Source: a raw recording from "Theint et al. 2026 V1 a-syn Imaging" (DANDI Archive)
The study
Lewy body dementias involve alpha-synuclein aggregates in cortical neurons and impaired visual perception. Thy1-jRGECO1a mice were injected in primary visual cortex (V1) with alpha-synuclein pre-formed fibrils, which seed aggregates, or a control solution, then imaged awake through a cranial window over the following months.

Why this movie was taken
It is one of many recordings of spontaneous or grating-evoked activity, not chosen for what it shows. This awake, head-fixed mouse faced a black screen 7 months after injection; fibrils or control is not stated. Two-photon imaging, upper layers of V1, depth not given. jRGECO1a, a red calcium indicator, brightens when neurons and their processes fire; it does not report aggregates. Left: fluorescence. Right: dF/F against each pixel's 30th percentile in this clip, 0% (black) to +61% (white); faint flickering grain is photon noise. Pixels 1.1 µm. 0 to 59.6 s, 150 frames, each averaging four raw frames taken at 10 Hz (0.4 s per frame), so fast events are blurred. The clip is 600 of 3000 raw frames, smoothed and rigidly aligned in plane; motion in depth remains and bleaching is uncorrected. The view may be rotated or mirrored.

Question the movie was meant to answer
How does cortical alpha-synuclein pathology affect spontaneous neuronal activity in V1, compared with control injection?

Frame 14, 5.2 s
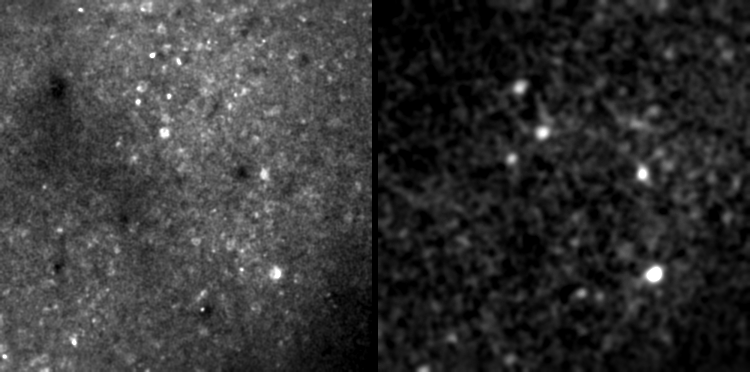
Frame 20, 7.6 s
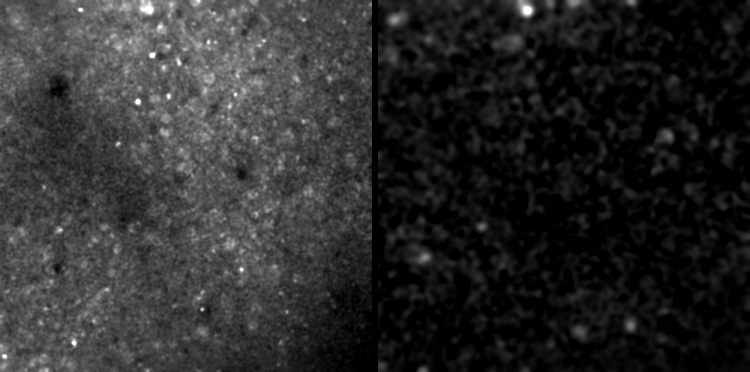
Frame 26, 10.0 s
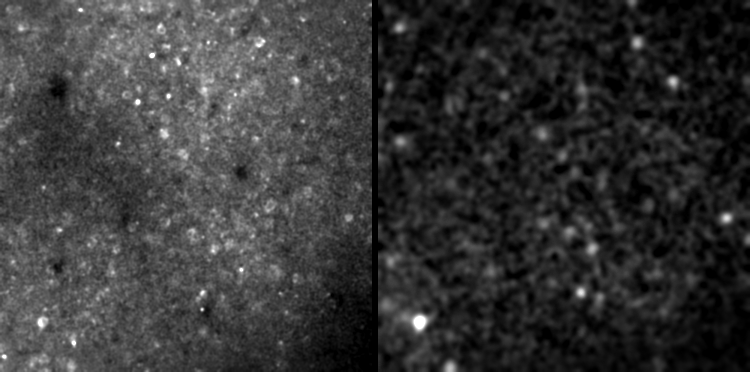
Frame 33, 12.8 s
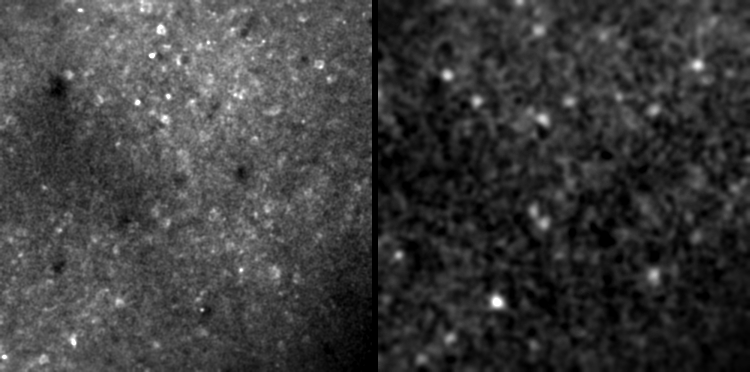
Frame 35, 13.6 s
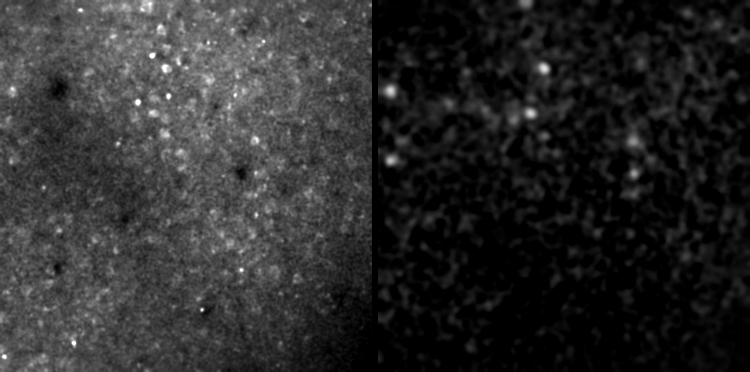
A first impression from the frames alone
A candidate sparse ensemble around the recurrent burster: separated cells that come on with it repeatedly. The outer cell is raised with the burster at 3.2, 26.0, 30.4 and 32.0 s. The nearer inner cell joins it at 21.2, 26.0, 30.4 and 30.8 s, and the farther inner cell at 20.4, 21.2 and 32.0 s. Some of these moments (21.2 and 30.8 s) fall in a nearly quiet field, so a field-wide neuropil rise does not easily explain them. The cells are well apart with other cells between, so long-range recurrent wiring or common input selective for these cells is possible. The inner two also fire without the burster (5.2 and 18.4 s), so the coupling is loose.

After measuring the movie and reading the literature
Two distant cells sometimes fire with a burster
In one minute of spontaneous activity in mouse visual cortex, two cells about 80 and 140 µm from a bursting cell joined 3 and 2 of its 5 bursts, while a third proposed partner was at noise level; loose co-activity between distant cells of this kind is common in this movie and in the five others opened.

Without a visual stimulus, cortical cells do not fire independently; scattered cells tend to be active together. The first reader proposed a set of four around a repeatedly bursting cell. The tests that would establish such a set came out against it or could not be run. Corrected for picking cells by eye among 90, the best pair (p 0.28) and best group of four (p 0.16) are unremarkable. After 35 s the links are only a trend (p 0.06 and 0.11). The full 300 s, visual tuning, behaviour and injection group were not available.

What is seen: of 11 claimed joint moments, 4 hold with both cells clearly active in the named frame, and 8 with a looser threshold and one frame of slack. The burster has five onsets. The outer cell joins 3, the farther inner cell 2; both miss the last bout. Their correlations with the burster, 0.447 and 0.55, survive motion measures, high-pass filtering, other masks and surrounds and loss of any single bout. The nearer inner cell fails: none of its 4 claimed moments, and r falls from 0.30 to 0.16 with motion removed. The reader's note that coupling is loose is right: at 5.2 s both inner cells fire while the burster is silent. The 'quiet field' at 30.8 s is partly a frame that is dim everywhere.

The burster is not special. In this clip 23 of 90 cells have a distant partner at r>=0.45, against 5.7 by chance; the burster has one. Far pairs keep part of their correlation between halves here and in 5 of 5 other movies. So the two links are probably ordinary co-activity (inference, about 60%) or chance noticed by eye (about 30%). Cause is untested.

Could processing make it? Averaging four frames cannot link cells 80-140 µm apart, but it merges events up to 0.4 s apart, making coincidences look tighter and hiding order. The excerpt, one fifth of the recording, leaves five bouts, which makes chance links easier to find. In-plane alignment leaves depth motion, which could raise several cells together; regressing on image similarity, an imperfect proxy, did not remove the two links. Low-baseline frames change how quiet the right panel looks, so I measured the left.

Co-active groups in spontaneous awake V1, above shuffle and tracked for weeks, are published (PMC8376248); nothing beyond the particular cells and indicator is new. Pair correlations in fibril-seeded cortex are also published (PMC8643497). The source paper could not be opened.

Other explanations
1. Chance overlap of busy cells noticed among many, about 30%. For: corrected p 0.28 and 0.16; only five B onsets; late p 0.06 and 0.11; the claimed frames hold 2-9 active cells against a usual 4, so they are not special moments. Against: no single bout carries the correlation; the population is above null. Most likely for N2.
2. Shared active period or arousal: a version of the best explanation, not excluded. For: r(B,F) is 0.23, 0.78 and 0.36 in successive thirds; without frames 44-60 and 74-86 it is 0.35, and O 0.43. Against: high-passed traces keep 0.49 (F) and 0.36 (O). No running or pupil data.
3. Motion, focus or neuropil artefact, about 7%. For: N2 falls from 0.30 to 0.16 with motion removed; surrounds of B and O share signal (r 0.21-0.41); motion in depth is not corrected. Against: O and F survive; distinct round spots.
4. A dedicated four-cell ensemble, about 3%. For: uncorrected p 0.0003. Against: N2 0 of 4 claimed moments; O-N2 r 0.08; F and O miss the last bout.

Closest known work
PMC8376248 (opened in passages): nearest. Same: awake mouse V1 layer 2/3, two-photon, spontaneous activity, co-active groups above shuffle. Differs: GCaMP6, blue screen, 5-minute sessions, formal clustering, cells tracked for weeks, no fibrils. Left as new here: only the indicator, black screen and individual cells; no new phenomenon.
PMC6968873 (opened in passages): correlation modules in mouse auditory cortex with a small stable core; modules more compact than chance.
PMC8643497 (opened in passages): fibril-seeded mice, somatosensory cortex; pair correlations against circular shifts show no group difference when stationary, higher during whisking.
PMC11785254 (opened in passages): altered spike coherence after fibrils, by electrophysiology.
PMC12923880 (opened in passages): model of V1 with like-to-like long-range links; cites mouse evidence for such wiring.
PMC4725109 (abstract only): distance and other factors in pair correlations, anesthetized cat V1.

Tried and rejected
- First split-half test (1-70 against 81-150) ranked F and O second and third of 89 in the second half; rejected because the shared bout at 80-83 leaked into it. From frame 88 the ranks are 11 and 9.
- Of B's five best partners in the first half, two others fell to r -0.20 and 0.16 in the second: eye-picked pairs often fail.
- B as an unusual hub: 3 of 90 cells have two or more far partners at r>=0.45 (null 95th percentile 3); B has one.
- Best seed in this movie 0.481, below its null 95th percentile 0.495; all five other movies exceed theirs.
- O leading B: r 0.46 at a 0.4 s lead against 0.45 at zero; too broad.
- N1 (166,119), beside N2 and active at 56.4 s: r 0.08 with B, not a member.
- Same-field replication: not possible.
- Scripts that failed in part were rerun.

